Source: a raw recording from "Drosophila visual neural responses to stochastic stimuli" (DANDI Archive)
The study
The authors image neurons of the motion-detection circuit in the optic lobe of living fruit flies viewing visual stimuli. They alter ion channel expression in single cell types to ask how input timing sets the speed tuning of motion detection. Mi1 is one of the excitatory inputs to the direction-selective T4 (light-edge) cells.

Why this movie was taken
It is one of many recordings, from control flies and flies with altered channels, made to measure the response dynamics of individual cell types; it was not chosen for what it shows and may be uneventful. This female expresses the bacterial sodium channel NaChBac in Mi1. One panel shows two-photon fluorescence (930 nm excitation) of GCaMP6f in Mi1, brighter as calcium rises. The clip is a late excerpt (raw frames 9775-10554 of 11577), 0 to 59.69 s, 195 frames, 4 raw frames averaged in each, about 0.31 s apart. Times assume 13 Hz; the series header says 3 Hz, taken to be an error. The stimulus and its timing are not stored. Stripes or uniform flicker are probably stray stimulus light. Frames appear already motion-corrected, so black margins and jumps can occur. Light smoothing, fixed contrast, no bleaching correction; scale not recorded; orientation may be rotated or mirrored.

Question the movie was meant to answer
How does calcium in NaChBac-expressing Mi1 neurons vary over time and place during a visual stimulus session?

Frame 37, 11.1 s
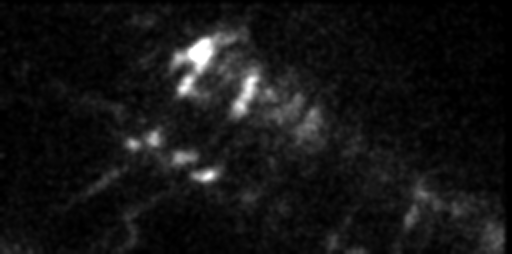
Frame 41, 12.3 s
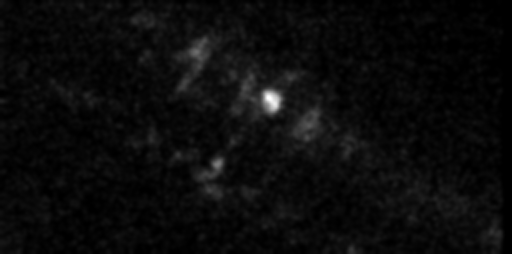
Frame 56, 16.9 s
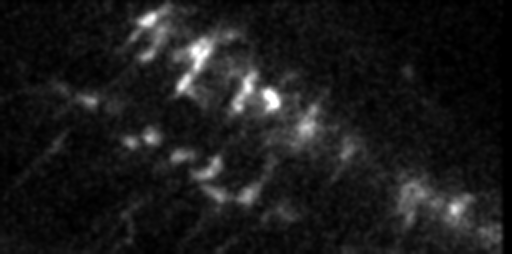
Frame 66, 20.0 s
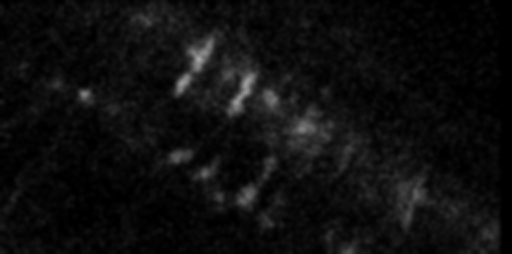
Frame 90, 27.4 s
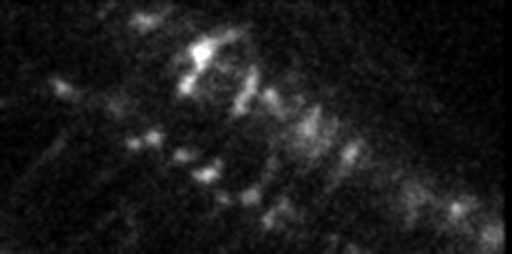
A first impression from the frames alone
Single NaChBac-expressing Mi1 columns fire abrupt, nearly isolated calcium flares of stereotyped height. Frames: the compact column is intense while its neighbours are faint at 12.3 and 42.5 s. The branched and rod-like columns go from near floor at 43.7 s to intense by 44.3 s. The rod jumps at 48.0 and 57.2 s while the rest runs down. Knowledge: Mi1 is normally described as a graded ON cell. NaChBac is regenerative, so it could turn graded input into all-or-none events. Inference: this would change Mi1 from a graded to a pulse-like input to T4, rather than merely slowing it. Indicator saturation, display clipping and patchy stimulus light could also equalize heights.

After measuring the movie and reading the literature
Sodium-channel Mi1 neurons flash in abrupt calcium pulses
In one fly whose Mi1 visual neurons carry a bacterial sodium channel, 21 of 24 measured spots jump from near floor in abrupt calcium pulses, of near-fixed height in 7 of them, while none of 25 spots in the single control fly do so; the cause is untested.

What cannot be tested comes first. The stimulus, darkness and voltage are not in these files, and the two other NaChBac flies do not clearly repeat the finding (gap in 1/20 and 0/29 ROIs). The cause is therefore inferred, for one fly.

Mi1 is a columnar ON neuron of the fly medulla whose voltage follows luminance and whose calcium normally shows a transient then a plateau. In this fly, with the sodium channel NaChBac in Mi1, arbors sit near a dim floor and jump: the branched column from 0.00 to 0.90 of its range between frames 144 and 145, the compact column to 0.79 and 0.86 while others average 0.17 and 0.11. A gap separates small wobbles from large flares in 21 of 24 ROIs, or 13 of 15 groups after merging similar ROIs. Distal and proximal arbors flare together, r=0.94.

The 'stereotyped height' claim must be narrowed. Tight heights with the gap occur in 7 of 24 ROIs. The branched column varies (CV 0.25-0.28) and, with the compact one, clips. Height depends weakly on drive. 'Nearly isolated' fails as a rule: 8 of 260 events had no companion.

Comparison is suggestive. The gap is absent in the control (0/25), slo RNAi (0/30) and slo overexpression (0/23), and noise does not explain that. Noise does largely explain the missing gap in the other NaChBac flies: the main movie degraded to their level gives similar values. But in those flies height grades with activity of other ROIs, slopes 0.76 and 0.59, which counts against fixed pulses.

I simulated the raw chain, including four-frame averaging. Fixed events reproduce the gap, low CV and asymmetric steps; graded Gaussian drive does not, even with a saturating indicator. Brief binary flashes with saturation also come close, so stimulus plus indicator is a live rival (about 30%). Averaging and the late excerpt did not create a gap from graded drive, but they hide pulses under 0.6 s apart, and the excerpt may sample a different stimulus from the control's. ROI averages mix cells, and clipping flattens three ROIs but not the unclipped tight ones.

I put regenerative NaChBac potentials at about 50%. The nearest opened paper reports such potentials in Kenyon cells (PMC12487611). What remains new is their likely calcium signature in a graded visual neuron. A change in what T4 receives was not measured. The source paper could not be opened. The decisive test is stimulus-aligned, full-rate imaging with contrast steps and darkness in several NaChBac and control flies, then voltage imaging.

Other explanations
1. Brief full-contrast (binary) stimuli plus a saturating indicator, membrane still graded: about 30%. This is the strongest rival and is not excluded. Simulated, it gives ratio 0.15-0.23 and CV 0.06-0.24, with up to 13 of 24 traces meeting both criteria, as close to the data as the event model. Also for: ~10 s gating shared with other movies, excess synchrony, dF/F 5-10 from a dim floor, peaks that cap. Against: it gives only 0-2 large downward steps (data 27; depends on the assumed decay), and slo and control flies, if shown the same stimulus, lack the gap (0/23, 0/25).
2. Graded drive plus indicator nonlinearity alone: about 8%. Simulations give ratios 0.33 or more.
3. A peculiarity of this one fly (health, sparse or dim labelling, imaging plane): about 10%. Fits the failure to see it clearly in the two other NaChBac flies; not testable.
4. Display, averaging, motion, focus: about 2%. Holds in unclipped ROIs; columns brighten separately.

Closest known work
Nearest opened: PMC12487611 (passages): NaChBac in fly Kenyon cells gives prolonged transient potentials in 5/7 cells vs 0/7 controls, and it cites plateaus in other neurons. Same: channel, animal, GCaMP6f. Differs: spiking cells, odour-evoked calcium reduced; no pulse trains in the passages read. What is left as new: pulse-like, cell-wide calcium events in a columnar visual neuron, in one fly.
PMC13211874 (passages opened): GCaMP6f in Mi1, control light response is a transient plus sustained plateau, linear filters. Same cell and indicator; no NaChBac in the passages returned.
PMC8891015 (passages opened): Mi1 membrane potential correlates with luminance; native channels.
PMC9474608 (source): not openable.

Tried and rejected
Strict all-or-none height: rejected. Travelling wave: lag does not follow position, r=-0.20. Fixed latency after each quiet period: first events scatter 0-3.7 s, with period starts set by eye. Refractory recovery of height: peak vs preceding interval rho -0.37 to 0.22, so a true pause is not shown; shortest intervals are 0.6-2.2 s and pulses closer than two frames cannot be separated. ~10 s gating as a NaChBac effect: rejected, also in slo (10.2 s); control 9.9 s not significant, p=0.28. Large-step count as evidence in noisy movies: rejected, slo RNAi has 142 up and 151 down, 333 169/85, 870 207/156. Graded Gaussian drive with or without saturation: does not reproduce the gap; binary flashes with saturation do.

